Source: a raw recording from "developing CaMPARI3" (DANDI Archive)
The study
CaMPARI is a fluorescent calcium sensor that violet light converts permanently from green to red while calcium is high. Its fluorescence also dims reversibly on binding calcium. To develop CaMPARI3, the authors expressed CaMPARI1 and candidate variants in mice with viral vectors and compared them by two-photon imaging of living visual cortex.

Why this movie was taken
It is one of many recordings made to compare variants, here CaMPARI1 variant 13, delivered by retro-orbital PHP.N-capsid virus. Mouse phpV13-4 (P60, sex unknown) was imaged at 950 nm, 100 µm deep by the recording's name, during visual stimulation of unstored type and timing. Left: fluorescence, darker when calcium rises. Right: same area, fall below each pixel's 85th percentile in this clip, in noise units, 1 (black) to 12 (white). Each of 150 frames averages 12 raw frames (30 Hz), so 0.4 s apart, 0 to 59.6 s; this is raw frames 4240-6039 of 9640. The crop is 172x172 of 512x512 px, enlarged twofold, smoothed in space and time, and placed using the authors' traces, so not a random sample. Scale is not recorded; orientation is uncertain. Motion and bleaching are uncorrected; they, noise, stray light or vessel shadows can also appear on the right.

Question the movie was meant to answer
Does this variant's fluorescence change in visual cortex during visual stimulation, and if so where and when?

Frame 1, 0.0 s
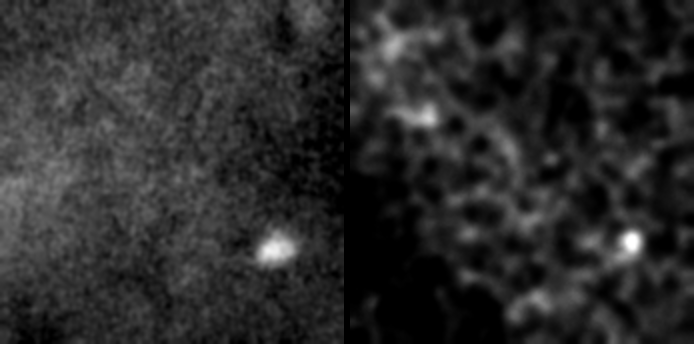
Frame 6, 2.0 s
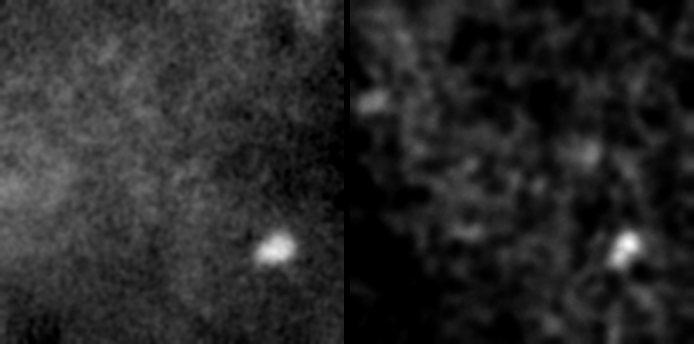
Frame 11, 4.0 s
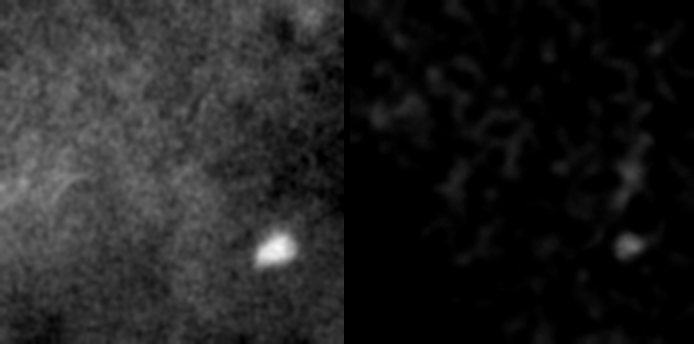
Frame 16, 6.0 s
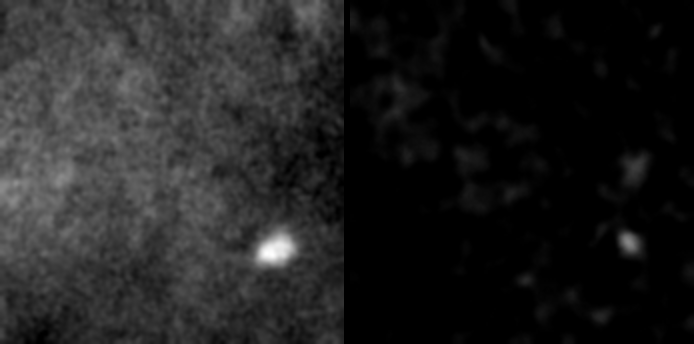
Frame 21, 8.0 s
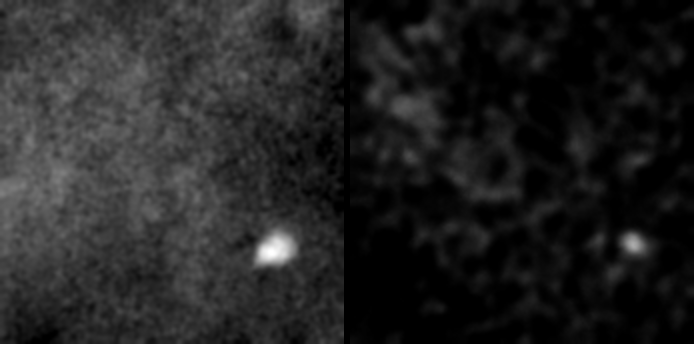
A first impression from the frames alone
The body's uneven share of the cycle could be stimulus tuning, because the clip may hold less than one full set of stimuli. Shown: the neuropil dims about every 8 s, while the body dims strongly at 0-2.4 s and 23.6-28 s, moderately in several cycles and hardly at all near 39.6 s. From the background: 9640 raw frames at 30 Hz is about 321 s, close to 40 cycles of 8 s. Inference: 40 trials would fit, for example, eight directions repeated five times, a common design in mouse visual cortex. This clip would then cover only seven or eight different trials. A tuned neuron would respond strongly to one or two of them, and failing to repeat within 60 s would not count against a somatic calcium response. The neuropil pools many differently tuned neurites, so it would dim on every trial. Against a simple version: cycles four apart, which would be opposite directions in a sequential order, do not match well, and movement also alters the body.

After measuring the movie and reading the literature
Uneven cell dimming; stimulus preference remains unproven
The tissue around one bright brain cell dims about every 8 seconds, in step with what is almost certainly the visual stimulus, while the cell itself dims by very different amounts; this fits a neuron preferring some stimuli, but the one-minute clip has no known repeats with which to prove it.

The deciding test could not be run. Showing that a neuron prefers some gratings requires repeats of each, and this clip holds only eight trials with an unknown order.

The observation itself is real. Around the bright body, the tissue dims every 240 raw frames, or 8 s. The body, with its local ring subtracted, falls in 6 of 7 measurable trials, but by 0.04, 0.13, 0.17, 0.04, about zero, 0.07 and 0.10. Its trial scatter is 17 raw units, against at most 6 in 48 patches of neuropil. A brighter body in the same mouse scatters far less relative to its signal (0.015 against 0.061).

Selection matters. The clip was placed to include the clearest dip, so the biggest trial is no random draw. Leaving it out, the scatter is still 12.7.

The cycle is almost certainly the stimulus. Three of six recordings, from two mice and two variants, share its phase against the microscope's frame count, which an animal's own rhythm would not. Dimming scales with tissue brightness, arguing against leaking screen light. Against this, three recordings show no cycle and the fitted minimum drifts by 4-9 frames between halves.

The first reader's guess at the design finds support in print. PMC9871923 used eight directions, 4 s of grating, 4 or 8 s of gray and five repeats. With 4 s of gray that is 9,600 frames; this recording has 9,640. That it was used here is inferred; the record does not say.

Strongly uneven body dimming appeared in 2 of 9 bodies measured, both in this mouse. The claim should go no wider. Trials four apart rank alike in this body (r = 0.82), unlike the reader's remark, but the tests give p = 0.06 and 0.29, and the second cell is unclear.

Two rivals remain. A weakly tuned cell may simply vary between trials. Movement may contribute: displacement correlates with dimming (r = 0.64, n = 7), and motion, width and neuropil terms together explain 59% of the flux variance. But motion terms fitted without the deepest trial underpredict it, and the largest displacement does not give the largest dip. Axial movement cannot be measured.

I put stimulus selectivity at about 60%. It would be ordinary: PMC9871923 already reports direction-dependent dimming of CaMPARI1 neurons as 'oriented cells', and PMC5519560 reports neuropil more reliable than cells. What is new is at most an example from an unpublished variant.

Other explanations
1. Trial-to-trial variability or brain state with little selectivity, about 0.25. Not excluded: each direction would appear about once; mice were lightly anaesthetised in the related study; PMC5519560 reports neuropil more reliable than cells. Against: neuropil is fairly steady while the body nearly skips trial 22.
2. Movement, mainly axial, as main cause, about 0.1-0.15. For: in-plane displacement correlates with dimming (r = 0.64, n = 7); linear motion/width terms explain 37% of flux variance, quadratic 52%, with neuropil 59%, though widths may follow brightness. Against: shifts at most about 1.1 enlarged px with a wide aperture; the largest (trial 24) does not give the largest dimming; with trial 20 held out, predictions are 0.88-0.91 against 0.81 observed; both halves, centre and edge dim in trial 20. Axial shift cannot be measured.
3. Neuropil bleed-through: unlikely as main cause. It predicts 0.93 for the held-out dip against 0.81, and the ring is subtracted.
4. Bleaching or clipping: rejected. The body brightens over the clip and unclipped pixels agree.
5. Screen-light leak: unlikely. A uniform offset would not scale with tissue brightness. Haemodynamic dimming of neuropil is not excluded, but would not single out this body.

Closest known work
Nearest: PMC9871923 (opened: searched passages and two long sections). CaMPARI1 vs CaMPARI2 in mouse V1, lightly anaesthetised, 950 nm, 8 directions x 5 repeats, 4 s grating. Same: green dimming during gratings, with a direction ANOVA defining 'oriented cells' (mean fraction 0.086 with CaMPARI1). Differs: local AAV, published sensors, full recordings with known stimuli. Left as new: only an example from the candidate variant 13 after systemic virus.
PMC6202339 (opened, passages): CaMPARI2 responses to 8 directions at 950 nm, with orientation-selective example cells. Differs: 8 s blank, other sensor.
PMC10570384 (opened, passages): 8 directions; 4 s grating and 4 s gray for jGCaMP7s. Differs: other sensor, mainly photoconversion.
PMC5519560 (opened, passages): V1 neuropil responses to gratings more reliable than neighbouring cells. Differs: OGB and GCaMP6s.
PMC10213453 (opened, passages): systemic AAV GCaMP7, 8 directions, reliable tuned cells. Differs: sensor and timing.

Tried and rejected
Clipped pixels dropped; neuropil regression; linear and quadratic motion/width regression with trial 20 held out; halves and centre-edge comparison; same-size neuropil patches; brighter-body comparison; surrogate test of the clock; brightness scaling against light leak; four-apart pairing test (suggestive, not relied on). My earlier reading of V12-6 as weakly clocked is withdrawn: its fit fails the surrogate test (p = 0.36). Ratio maps in a check have a colour centre that makes weak trials look red; numbers were used. Onset guess of raw 110 mod 240 in a check was replaced by 120 after a check. Smoothing (0.4 s, 1 raw px) and 12-frame averaging blur timing but cannot create an 8 s cycle or unequal trials. Excerpt selection can: the clip was placed around the clearest dip, so trial 20's size and the strength of the unevenness are inflated; scatter remains without it. The full 9,640 frames were not available, so the first reader's decisive test could not be run.

